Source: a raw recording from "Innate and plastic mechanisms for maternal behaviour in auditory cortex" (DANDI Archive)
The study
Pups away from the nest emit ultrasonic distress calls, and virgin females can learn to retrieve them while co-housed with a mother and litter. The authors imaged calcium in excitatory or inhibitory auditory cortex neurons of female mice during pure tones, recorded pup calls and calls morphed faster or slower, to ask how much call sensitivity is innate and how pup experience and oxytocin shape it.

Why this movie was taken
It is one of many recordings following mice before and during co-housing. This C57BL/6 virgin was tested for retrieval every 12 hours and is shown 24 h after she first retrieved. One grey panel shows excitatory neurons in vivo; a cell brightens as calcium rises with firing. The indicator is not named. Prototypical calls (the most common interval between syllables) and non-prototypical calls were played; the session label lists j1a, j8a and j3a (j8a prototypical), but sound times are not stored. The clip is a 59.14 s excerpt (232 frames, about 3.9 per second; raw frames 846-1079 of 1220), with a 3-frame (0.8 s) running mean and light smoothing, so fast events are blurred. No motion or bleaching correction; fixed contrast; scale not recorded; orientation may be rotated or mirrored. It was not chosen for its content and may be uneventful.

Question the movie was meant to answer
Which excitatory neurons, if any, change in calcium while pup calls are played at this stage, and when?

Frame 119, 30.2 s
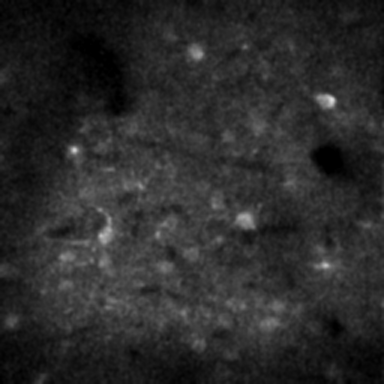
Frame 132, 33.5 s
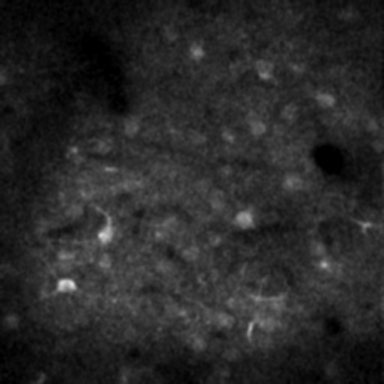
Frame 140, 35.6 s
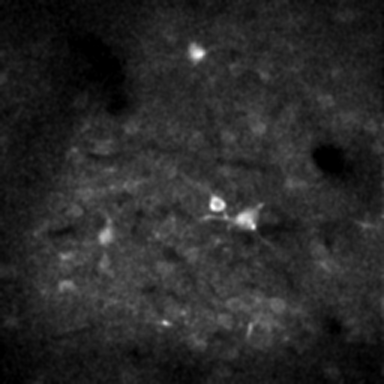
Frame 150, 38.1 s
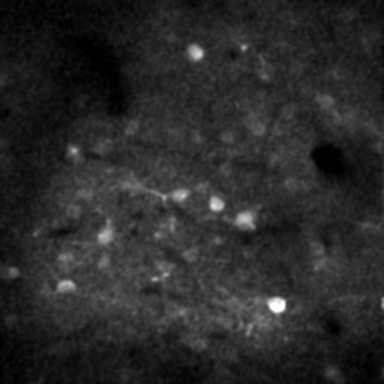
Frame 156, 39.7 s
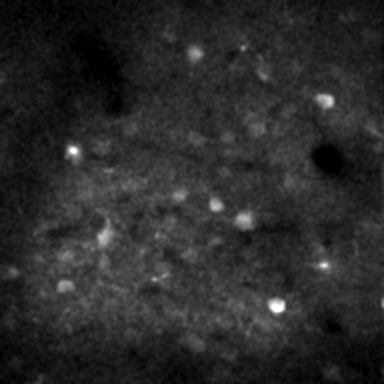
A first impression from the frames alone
The same four-member group activates twice, near 30.2 s and near 39.7-40.5 s. The notes treat the 30 s and 39-40 s events separately, but their members overlap. At 30.2 s the soma above the round vessel brightens again, the star-like profile intensifies, the compact upper-left soma flashes, and the left neuron's curved process stands out, all as the haze peaks. At 39.7-40.5 s the same four light up with the highest haze so far. They are far apart in the view and do not touch, and many neighbours stay dim, so this is not general brightening. Inference: they may be a recurring assembly sharing an input, possibly the same call, or cells that are reliably recruited in the same internal state. A repeated depth excursion exposing the same cells is the main alternative.

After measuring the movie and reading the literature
Same few scattered neurons light up together twice
In the hearing cortex of a mouse played pup calls, three or four widely spaced cells brightened together at about 30 seconds and again at about 40 seconds, probably because they shared an input twice, although one minute of film without sound times cannot say whether a call did it.

What cannot be tested comes first. Sound times, behaviour and the rest of the recording are missing, so nothing here shows what drove these cells.

In a minute of film from the auditory cortex of a virgin mouse that had recently begun to retrieve pups, the first reader saw four scattered profiles brighten together near 30 s and again near 40 s. Three of the four do so clearly: the soma above the round vessel, the star-like profile below it and the upper-left soma start rising at f117-118 and f153-155. The left neuron's curved process rises both times, but its soma hardly does at the second. A fainter cell at (290,183) joins both, and it and the core three rise again weakly near f170.

The plane did not visibly move. Displacement is one pixel or less and vessel area is unchanged. Quiet cells that dim strongly during the real shift near f44 do not do so at either event, though one brightens slightly at the second, and structure correlation at f158 is just below its usual range. Haze spill is too small. The 3-frame running mean blurs onsets and widens coincidence by under a second, but cannot make separate cells flare; the shifted traces carry the same blur. The excerpt limits the count to two clear events.

Is the overlap more than luck? The evidence is moderate and mixed. The core three, chosen because they were noticed, give p of about 0.008. A search for any four cells finds the same moments in both ROI sets, p=0.027 among 26 hand-drawn cells but 0.116 among 94 automatic ones. Of 97 pairs of haze peaks, f119/f158 shares the most responders relative to chance, 8 of 13 and 23 (p=0.0024), but this weakens to 0.05-0.08 at stricter thresholds and would not survive correction for all pairs. The group is not a closed unit: members fire alone, the second event draws in others, and rises are almost uncorrelated outside the events.

The best reading is a shared drive recruiting a sparse, overlapping set of cells, by a repeated call or a change in internal state. A 10 s spacing of large haze peaks hints at regular trials, but a periodicity test was not significant. Comparable repeats occur in three of four other movies, one a tone session. Recurring co-active groups are established in visual cortex (PMC8376248), and sparse, varying ensembles in auditory cortex (PMC12685297). The source paper could not be opened. Only this instance is new; the full recording aligned to sound times would test it.

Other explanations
1) Chance overlap of independently bursting cells, picked out afterwards: about 30%. For: 94-ROI search p=0.116, overlap not surviving correction, members fire apart. Against: core three p about 0.008, 26-ROI search p=0.027, first of 97 pairs, third weaker joint rise.
2) Repeated internal-state events (movement, arousal, slow network fluctuation) and 3) two presentations of the same call: both are forms of the shared drive and cannot be separated without behaviour and sound times. Similar four-cell repeats occur in a tone session and in other mice, so nothing points to pup calls specifically.
4) Repeated depth excursion: about 5%. Against: shift 1 px or less, vessel area unchanged, and quiet cells that dim strongly at f44 do not dim so at either event. For: structure correlation slightly low at f158 and one quiet cell +9 units at event 2.
5) Haze contamination: under 5%. Haze moves a few units against rises of 26-129, and regression leaves them.

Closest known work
PMC8376248 (opened), the nearest opened in kind: visual cortex of awake mice, recurring co-active layer 2/3 groups in spontaneous and evoked activity, tested against circular shifts. Same phenomenon and test; differs in area, number of events and tracking over weeks.
PMC12685297 (opened): auditory cortex; repeats of one sound recruit differing sparse co-tuned ensembles, spatially intermingled. Same sparse, partly overlapping recruitment; differs in known tones and holographic stimulation.
PMC8186908 (opened): auditory cortex; all-or-none population responses to repeated sound. Differs in wide-field imaging under anaesthesia and slices.
PMC4697675 (not opened, opening seen): model abstract citing mouse auditory cortex imaging in which local activity falls into few patterns.
PMC6618552 (Rothschild 2013, ensemble correlations after parturition): not openable; known from the reference list of PMC13321355 (opened), by title nearest in topic.
Left as new: only this instance, in one new-retriever field.

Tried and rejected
Period test for regular sound trials: not significant in any movie at 38-40 frames; no positive control with known sound times, so weak evidence. Whole-map pixel recurrence: f119/f158 scores 0.65 (99.6th percentile), but the top pair, f172/f201, coincides with repeated firing of one bright cell, (130,128), so the measure does not test assemblies. Depth excursion and haze contamination: disfavoured. Fixed firing order: (290,183) is last both times, but the core cells' first-event half-rises lie within one frame (f117.3-118.3), too close to order after a 3-frame running mean. The left soma as a full member: dropped.

